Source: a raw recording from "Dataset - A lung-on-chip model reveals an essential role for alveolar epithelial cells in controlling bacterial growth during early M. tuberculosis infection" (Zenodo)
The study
The authors infect a lung-on-chip model containing alveolar epithelial cells with M. tuberculosis, and take time-lapse image stacks from which fluorescence intensity over time is extracted. Strain, treatment, host species, infected cell type and time since infection are not recorded for this file.

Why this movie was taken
It is one of many recordings collected to measure bacterial growth rates, and was not picked for any event. Left: transmitted light, one z-plane (plane 12 of 14 in frames 1-3, plane 9 in frames 4-8); small fixed rings are probably chip membrane pores. Right: the same area, maximum projection of 14 planes 5 µm apart, so depth is lost. Green is inferred to be fluorescent bacteria; single rods are unresolved and the halo is out-of-focus light. Magenta is a second fluorescence channel, label unknown. The crop is 89 x 75 µm. Steps are inferred to be 4.5 h: frames 1-3 cover 0-9 h, then after a gap of unknown length frames 4-8 cover another 18 h. Focus, position and brightness can jump between frames 3 and 4. Background is subtracted; contrast is fixed over time.

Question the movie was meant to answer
How, if at all, do the amount and extent of bacterial fluorescence change over time?

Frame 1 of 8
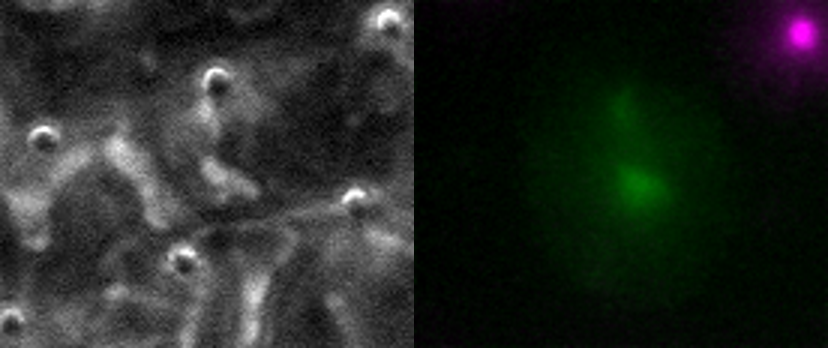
A lung-on-chip rebuilds the air–blood barrier on a porous membrane, with alveolar epithelial cells on its air-facing side; such chips usually carry endothelium on the other side, and macrophages can be added. *M. tuberculosis* that reaches this surface can be taken up by macrophages or epithelial cells. In other work, virulent strains survive by blocking phagosome maturation, and their populations typically double in about 18–24 h, although some intracellular groups are faster [PMC13522540]. Fluorescence from a strain that makes its own reporter therefore serves as a proxy for bacterial mass: growth should brighten and enlarge a focus, while killing or reporter loss should dim it. The recording tests which of these happens here over many hours.

At the start, the bacteria form a small, dim focus roughly 10 µm across, with a fainter one about 16 µm away. The main focus is probably a clump of several rods, though blur prevents counting. It overlies a bright, elongated body in the cell layer, but the projection cannot show whether the bacteria are inside a cell. The surrounding layer appears continuous, its irregular ridges probably cell edges or processes. A compact object in the second channel, nearly 50 µm away and lying over a membrane pore, could be a labelled cell, nucleus or debris, and shows no contact with the bacteria.

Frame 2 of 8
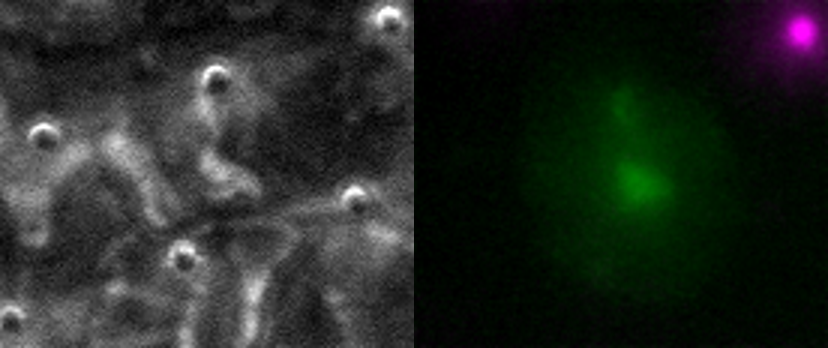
The bacteria hold their position over these 4.5 hours and gain about a fifth more fluorescence. The main focus, its fainter neighbour and the halo all rise by a similar fraction, so the gain is more than one focus becoming sharper. Doubling once a day would add only about 14% in this time, so the rise fits net growth at least that fast. One step cannot separate growth from more reporter per bacterium or a small brightness change shared by the whole image, but arrest already looks less likely. No new focus appears, so there is no sign of spread.

The host layer is steady: its ridges keep their arrangement, with only small changes in sharpness and outline, and the bright body under the main focus stays in place. If that body belongs to an infected cell, the cell has not visibly moved away, detached or broken up. The object in the second channel remains separate and essentially unchanged.

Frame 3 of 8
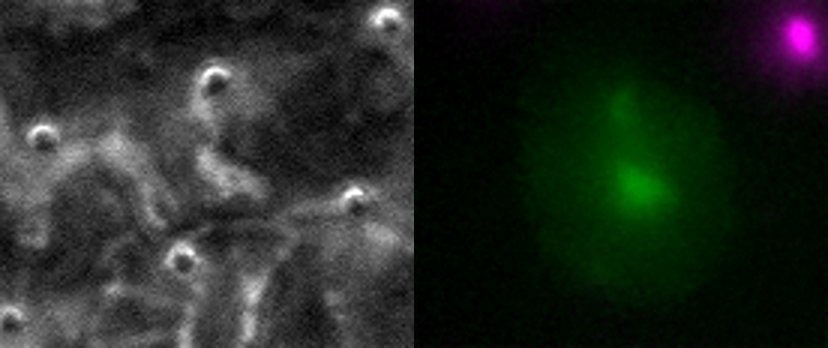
The bacteria gain roughly another fifth to a quarter in fluorescence while staying in place, and the main focus, its neighbour and the halo again rise together. Over these nine hours the total is up about 40–50%, compared with the 30% expected from once-a-day doubling, so net growth is now more plausible than arrest; more reporter per bacterium could still contribute. With no new focus, any added bacteria are probably staying packed within the existing clump, inside a host cell or on its surface.

The host layer remains continuous. The bright body beneath the focus looks broader, while the arched ridge nearby does not grow, which suggests a local change around the bacteria, although ridges look softer in this frame and some of the broadening may be defocus. The object in the second channel lengthens slightly and its centre shifts by about 1 µm, which could be a cell changing shape or passive movement. It comes no nearer to contact with the bacteria.

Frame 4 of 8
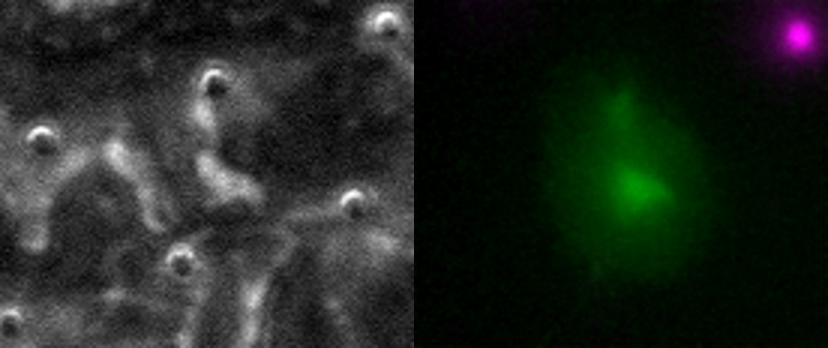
The bacteria remain in the same two places across the unrecorded gap, with no sign of dispersal or clearance, but they show no clear net gain. The main focus is about 5% brighter, its neighbour is unchanged, and the summed light is about 6% lower because the outer halo has contracted. That contraction fits the bacteria now lying nearer the middle of the imaged depth, so fewer very blurred planes enter the projection. The gap may have been short, growth may have paused, or the new run may record brightness differently; with the elapsed time unknown, this step gives no growth rate.

The host layer also keeps its arrangement, with the arched ridge and the bright body beneath the main focus still recognisable, so the cells here have neither detached nor been replaced by migrating neighbours. A bright strip now runs more clearly from near that body toward the adjacent pore, under the fainter focus. Both foci might therefore lie along one cell or cell border, though the new transmitted-light plane could explain the sharper strip.

The object in the second channel is smaller and rounder again, so its earlier lengthening was not sustained, and it remains well away from the bacteria.

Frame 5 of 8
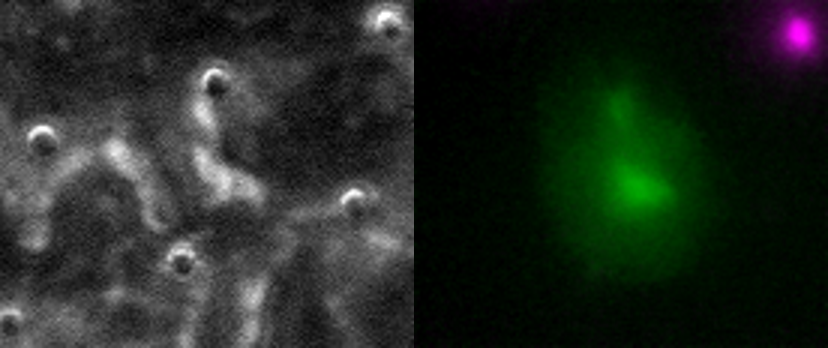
The bacteria gain about a quarter more fluorescence over this interval, and this step is better evidence for growth than the one across the gap. The main focus, its neighbour and the surrounding out-of-focus light all rise, whereas refocusing alone would tend to sharpen one at the expense of the other. The gain is larger than the 14% that once-a-day doubling would add in 4.5 hours; faster division, more reporter per bacterium or an imaging change could account for the excess.

The added bacteria probably stay packed with their parents: the main focus keeps its wedge shape and position. Light between it and its neighbour rises slightly more than either focus, but their overlapping halos could explain that without bacteria bridging the space.

The host strip under the foci thickens, and the dim gap between its two segments begins to fill, while the arched ridge nearby keeps its size. The strip could be an infected cell swelling or spreading, or could partly be the bacterial mass itself. Fine ridges near a neighbouring pore fade, probably through thin cell edges shifting. No cell visibly rounds or detaches, but nothing here reports host viability, and bacteria can keep growing as a clump within a dead host cell [PMC5319838].

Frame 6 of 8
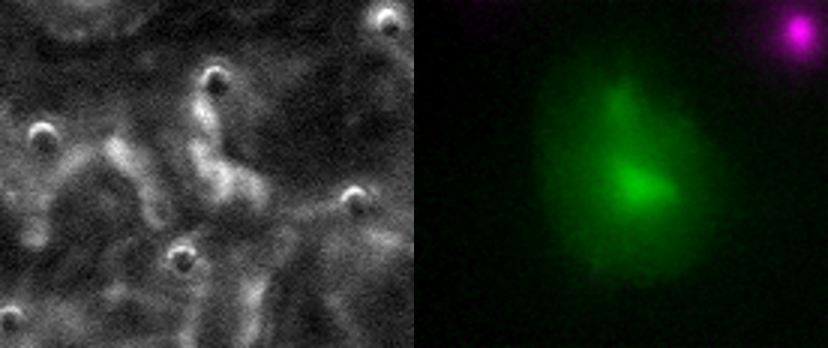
The bacteria gain nearly another quarter in fluorescence, so there are now two successive rises in the same imaging run. The halo brightens by the same fraction as the main focus, which argues for more total reporter rather than sharper focus. Over these nine hours the light rises by more than half, an apparent doubling in roughly 14 h; that is faster than once a day unless reporter per bacterium or imaging brightness also rose. There is no sign that the host is stopping net growth.

Light between the foci rises somewhat more than in the main focus, and the fainter focus broadens, probably as daughter bacteria pack around the existing clumps, but overlapping blur still prevents calling this a bridge. No separate new focus appears.

The bright host strip continues to thicken beneath both foci, and its two segments are now nearly joined, without rounding or detachment. Its selective growth, while neighbouring ridges stay the same size, ties the change to the site of infection. About 25–30 µm from the nearer focus, a broad curved outline enters at the edge of the field, probably a cell moving or spreading there. It does not touch the bacteria, and its type is unknown.

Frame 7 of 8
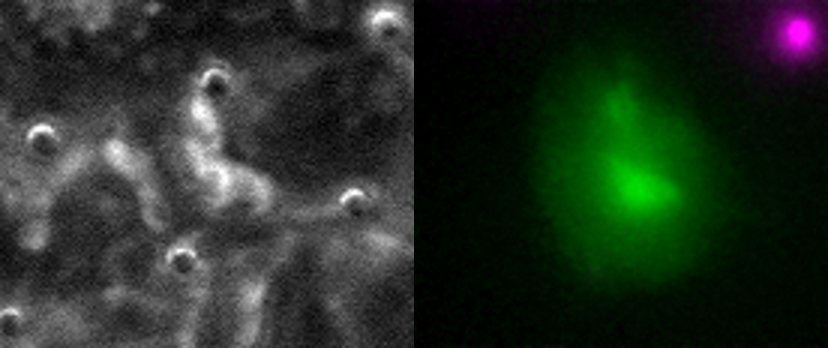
The bacteria brighten for a third successive interval, now by about 30%, so sustained net growth is the simplest reading of this run. Both foci and the halo around them gain light together, which again argues for more total reporter and against a focus shift, though higher expression per bacterium remains possible. The main focus keeps its wedge shape and lengthens only slightly, so daughters are probably packing into the existing clump, perhaps also in depth, which the projection hides. The fainter focus also strengthens, suggesting that both groups are growing, although it sits partly in its neighbour's blur.

The host strip beneath them is clearly wider, and its two segments now form one continuous body whose end has curled into a hook, still without rounding or detachment. Elsewhere, the broad curved outline at the field edge has given way to granular patches, so that cell has probably moved on or changed shape, or shifted in height. This activity does not reach the bacteria, and no new focus appears. The second-channel object looks larger and brighter but stays in place; its core is at the display limit, so the apparent widening may be extra brightness.

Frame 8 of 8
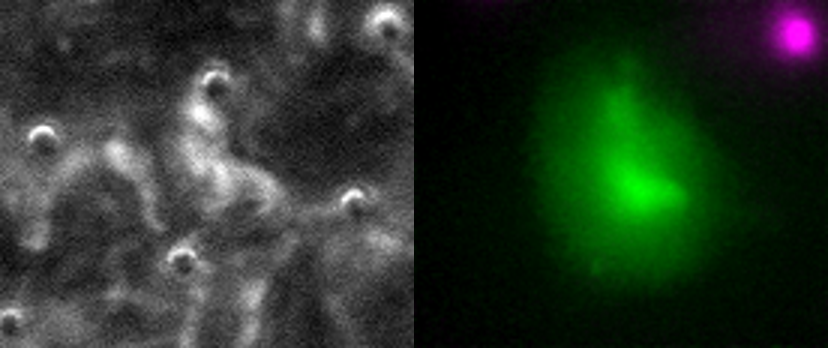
The bacteria keep accumulating reporter, a fourth successive rise in this run and, at about 33%, one of its clearest steps. The main focus, its neighbour and the surrounding halo all brighten, so sustained net growth remains the best reading; higher expression per bacterium could contribute. Within this run the total light has risen about 2.7-fold in 18 h, while the main focus has enlarged only about 1.5-fold, as expected when most daughters stay packed in place.

The wedge's tip extends about 1 µm, on the side away from the fainter focus, and a more continuous band now links the two foci. Daughters may be packing along the host strip beneath, though overlapping blur could still produce the link.

The strip widens again, nearly doubling its area since this run began while other ridges keep theirs. Its end reaches farther in the same direction as the bacterial tip and opens into a looped outline. This could be an infected cell swelling or spreading, or bacterial mass adding to the contrast; the bacteria's location inside it remains unproven. Elsewhere, the granular patches fade and a new bright body appears at the field edge about 14 µm from the second-channel object, possibly a cell arriving or rising into focus. That object looks larger and brighter again but stays far from the bacteria.

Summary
A lung-on-chip supports a living cell layer on a porous membrane, where *M. tuberculosis* can persist and divide slowly. If the fluorescence is a bacterial reporter, its total light tracks bacterial mass. From 0 to 9 h (frames 1–3), a compact main clump and a fainter one about 16 µm away stayed in place and gained about 40–50% in light. Both remained after a gap of unknown length, with no clear net change across it. Over the next 18 h (frames 4–8), the clumps and their halo brightened by about 25–33% at each step, 2.7-fold in all, and the light between them became more continuous. Division with daughters packing beside their parents explains this best, though more reporter per bacterium could contribute. No separate new focus appeared in this small field.

The host strip beneath the clumps thickened steadily: its two segments merged, its area nearly doubled in the second run, and its end became looped, without visible rounding or detachment. Neighbouring ridges kept their size, while cells at the field edge came and went. The object in the second channel stayed apart from the bacteria.

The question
Bacterial fluorescence increases clearly, while its extent grows less: in the second run total light rose 2.7-fold, but the main clump enlarged about 1.5-fold and lengthened from about 9 to 13 µm. Summed display brightness gives an apparent doubling time of about 14–18 h in the first run and 12–14 h in the second, faster than the usual 18–24 h but within the range reported for fast intracellular groups [PMC13522540]. These figures assume 4.5 h steps and that light is proportional to bacterial number. Frames 5–8 are the best evidence, because clumps and halo rise together within one run; frames 1–3 agree. The step between runs cannot be timed. Three other infected sites brighten 2.3–3.0-fold over the same frames with similar step sizes, so growth is probably general, but a shared drift in imaging brightness could inflate the rate. Raw intensities with a fluorescence standard would settle it. Blur prevents calling the light between the clumps true spread.

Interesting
1. Both clumps overlie one host strip, and in frame 8 the main clump's tip and the strip's end both reach farther the same way. Bacteria may be growing inside one cell or along its border; in other lung-on-chip work, bacterial cords grow inside alveolar cells and between them [PMC10642369]. The overlap is fairly clear; the intracellular location is a guess. A membrane label with confocal sectioning would test it.

2. The strip thickens as bacterial signal rises while nearby ridges do not, so the change is local and well supported; its cause is not. A loaded cell could be swelling or spreading, or the bacterial mass could itself add contrast. The absence of rounding does not prove the cell alive, since bacteria can keep growing as a clump in a dead host cell [PMC5319838]. Tracking infected and uninfected cells in the same chips, with a death dye, would separate these.

3. The second-channel object lies over a membrane pore, looks larger and brighter in frames 7 and 8, but barely moves and never approaches the bacteria. It could be a stationary labelled cell, a dying cell or debris. Its separation is clear; its identity is not. Identifying the label, adding a viability dye and following many such objects near and far from bacteria would test for recruitment.

